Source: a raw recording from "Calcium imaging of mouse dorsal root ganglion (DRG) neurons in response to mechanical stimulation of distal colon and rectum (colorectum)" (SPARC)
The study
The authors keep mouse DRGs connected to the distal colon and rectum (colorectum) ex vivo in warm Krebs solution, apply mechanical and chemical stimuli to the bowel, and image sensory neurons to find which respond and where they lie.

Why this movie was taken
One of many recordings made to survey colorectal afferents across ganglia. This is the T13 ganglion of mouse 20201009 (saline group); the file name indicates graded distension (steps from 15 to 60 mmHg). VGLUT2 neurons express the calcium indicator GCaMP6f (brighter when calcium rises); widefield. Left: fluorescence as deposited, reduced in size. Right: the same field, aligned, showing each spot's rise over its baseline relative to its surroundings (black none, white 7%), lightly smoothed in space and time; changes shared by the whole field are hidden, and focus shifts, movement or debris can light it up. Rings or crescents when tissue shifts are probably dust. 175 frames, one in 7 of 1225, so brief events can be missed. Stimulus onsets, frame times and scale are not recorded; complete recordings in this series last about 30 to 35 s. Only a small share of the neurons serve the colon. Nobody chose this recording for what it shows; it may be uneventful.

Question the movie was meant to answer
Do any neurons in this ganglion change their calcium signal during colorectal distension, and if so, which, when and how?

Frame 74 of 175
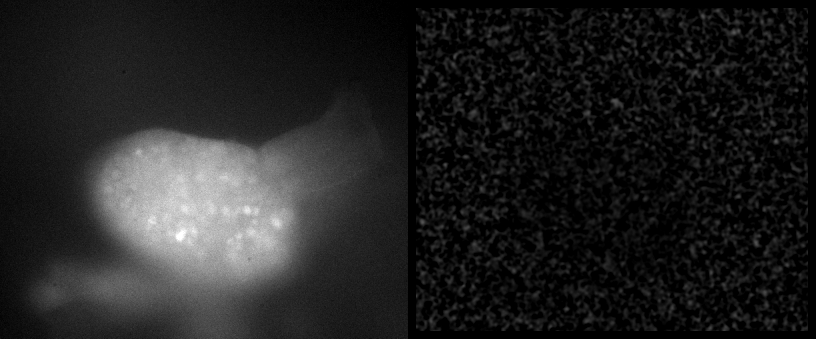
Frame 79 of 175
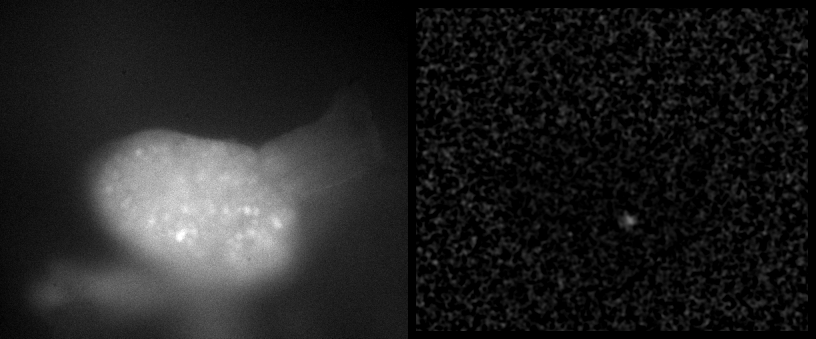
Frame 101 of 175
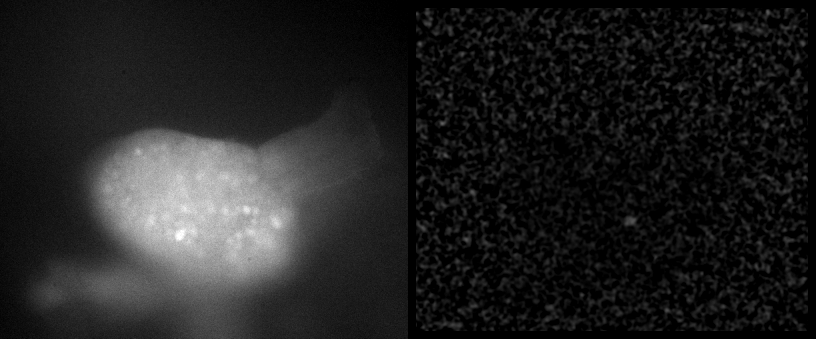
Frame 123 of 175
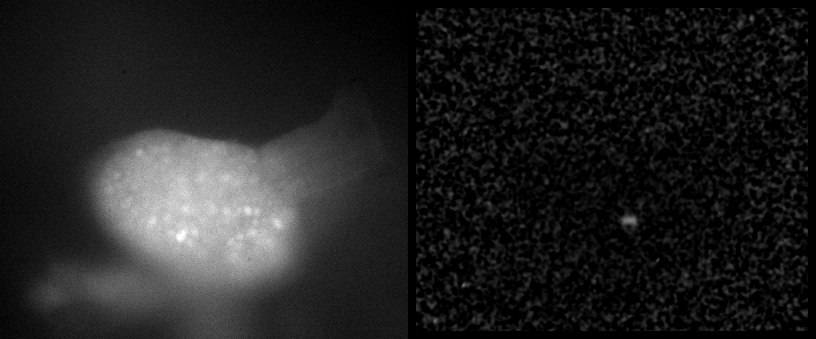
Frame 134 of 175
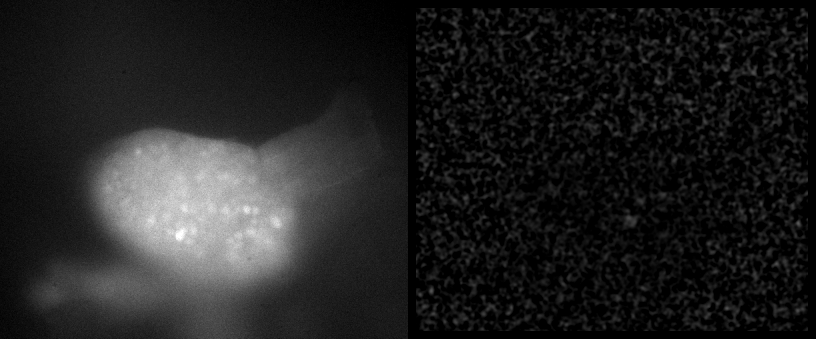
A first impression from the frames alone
A single dim neuron fires clearly only during the third and fourth ganglion displacements, like a high-threshold afferent. Frames: the soma is absent from the rise map through frame 74, faint at 75, clear at 79-80, active again at 95-101, strongest around 110-120 and gone by about 140. My notes put its averages over the four displacements at about 0, 0.7, 3.0 and 4.4%. Established: GCaMP6f brightening in a DRG soma reports spike-driven calcium entry, and mouse splanchnic serosal and mesenteric afferents are typically high-threshold. Inference: the displacements track rising bowel pressure and this cell codes the upper steps. Direct pull on the nerve could also excite it, and nothing here shows that it is colonic.

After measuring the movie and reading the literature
One nerve cell brightens during stronger bowel-stretch steps
In one recording of a mouse sensory ganglion still wired to the bowel, one nerve cell stayed silent in the first of four presumed bowel-stretching steps, was at most marginal in the second and brightened clearly in the third and fourth, as an already described class of high-threshold bowel nerve cells does.

Not testable here: there is no pressure record, no repeat or shuffled order, no traction control, no shear test and no label for colonic cells. What follows concerns one cell in one recording.

The whole ganglion is pushed aside four times, farther each time. The authors used four 5-s steps of 15, 30, 45 and 60 mmHg and report that distension moves the ganglion, so I infer that these are the distensions, in that order.

One soma, not distinguishable by brightness at rest, averages -0.03, 0.77, 3.25 and 4.90% in the four steps. At 375 other positions no step mean exceeded 1.41%. The second step is marginal. The rises lag the movement by about two frames and fade after both releases.

Could handling of the data have made it? The rise map was prepared for display, but the response is present in the deposited fluorescence on the left, without registration (2.77 and 3.96% in steps 3 and 4) and with every ROI and surround tried. Keeping one frame in seven cannot create a rise lasting tens of frames, but it blurs exact onsets and hides single spikes. Motion accounts statistically for two thirds of the variance, as it must for any step-locked cell. Motion does not account for the collapse and rebound inside step 3, a 3.44% change with position fixed, beyond all 444 control positions. I accept a real calcium response.

The likely meaning is ordinary: a high-threshold colorectal afferent. The source paper defines that class as answering 30, 45 and 60 mmHg but not 15, and reports colorectal neurons concentrated in T13 and L6. The same group found the class in lumbosacral ganglia. The first reader's "only the third and fourth" should be softened because of the marginal second step.

Against this reading: strength and order are confounded in a single ascending series; signal persists between steps 3 and 4; firing within step 3 is irregular; pull on nerve or mesentery grows with the same steps, and splanchnic mesenteric afferents respond to such stretch. The fall at constant displacement makes direct pull less likely but does not exclude it.

None of 5 other movies repeats it. Lyr1 is probably the second focal plane of the same trial and shows only a faint broad step-4 rise. One spot in another T13 ganglion responds in step 3 only; its neighbour that passed more of the rule sits on dust.

Conclusion: a genuine response in 1 cell, about 0.70 likely to be a high-threshold colorectal afferent, a class already in the source paper. Only the pause within one step is unusual, and it was seen once.

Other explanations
1) Pull on nerve, mesentery or ganglion excites the cell. For: displacement grows with step number. Against: large fall and recovery at constant displacement; this weakens direct pull but does not exclude fluctuating firing under constant pull. Not tested. About 0.15.
2) Bursting unrelated to threshold, or sensitization by repeated stretch in an ascending series. For: order is confounded with strength; the f89-92 rebound is not tied to any step; isolated transients occur in the shear movie. Against: onsets follow two steps and declines follow two releases. About 0.12.
3) Motion, focus, dust or processing artefact. For: 67-69% of variance is motion-explained. Against: rises in the unregistered left panel too, lag, decay, fall at constant position, no sharpness step, no comparable position elsewhere. About 0.03.

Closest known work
Nearest: PMC7991386 (opened): same group, preparation, stimulus and T13 ganglia; reports HT-muscular afferents as a class. Nothing is left as new except the pause and rebound inside one step, seen once.
PMC6513768 (opened, passages): same method in L5-S1; 18.2% HT muscular in L6, threshold above 20 mmHg; different ganglia.
PMC6288476 (opened, passages): review; serosal and mesenteric afferents respond to high-threshold stretch; mesenteric ones are splanchnic only and answer mesenteric stretch, which supports rival 1.
PMC6971316 (opened, passages): whole splanchnic nerve discharge rises through a distension ramp; not single somata.

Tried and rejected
Second cell near (204,225): step means negative, rise at f100-106 near noise. (236,180), about 1% in steps 3 and 4: brightest cell group, slow rise, also in Lyr1; not counted, and not excluded as weak activity. Lyr1 as a second trial: rejected. 20200329 was first read with the main movie's step times; redone with its own (f63-87, 95-119, 128-152) and still no comparable cell. 20200825 step-4 rises (4-6%): two of the four spots are on dark debris (local contrast -25 and -34%), the others near the edge; treated as motion, though a real response in the latter is not excluded. Search for the f89 pause in Lyr1: uninformative, since step 3 is not detected there.

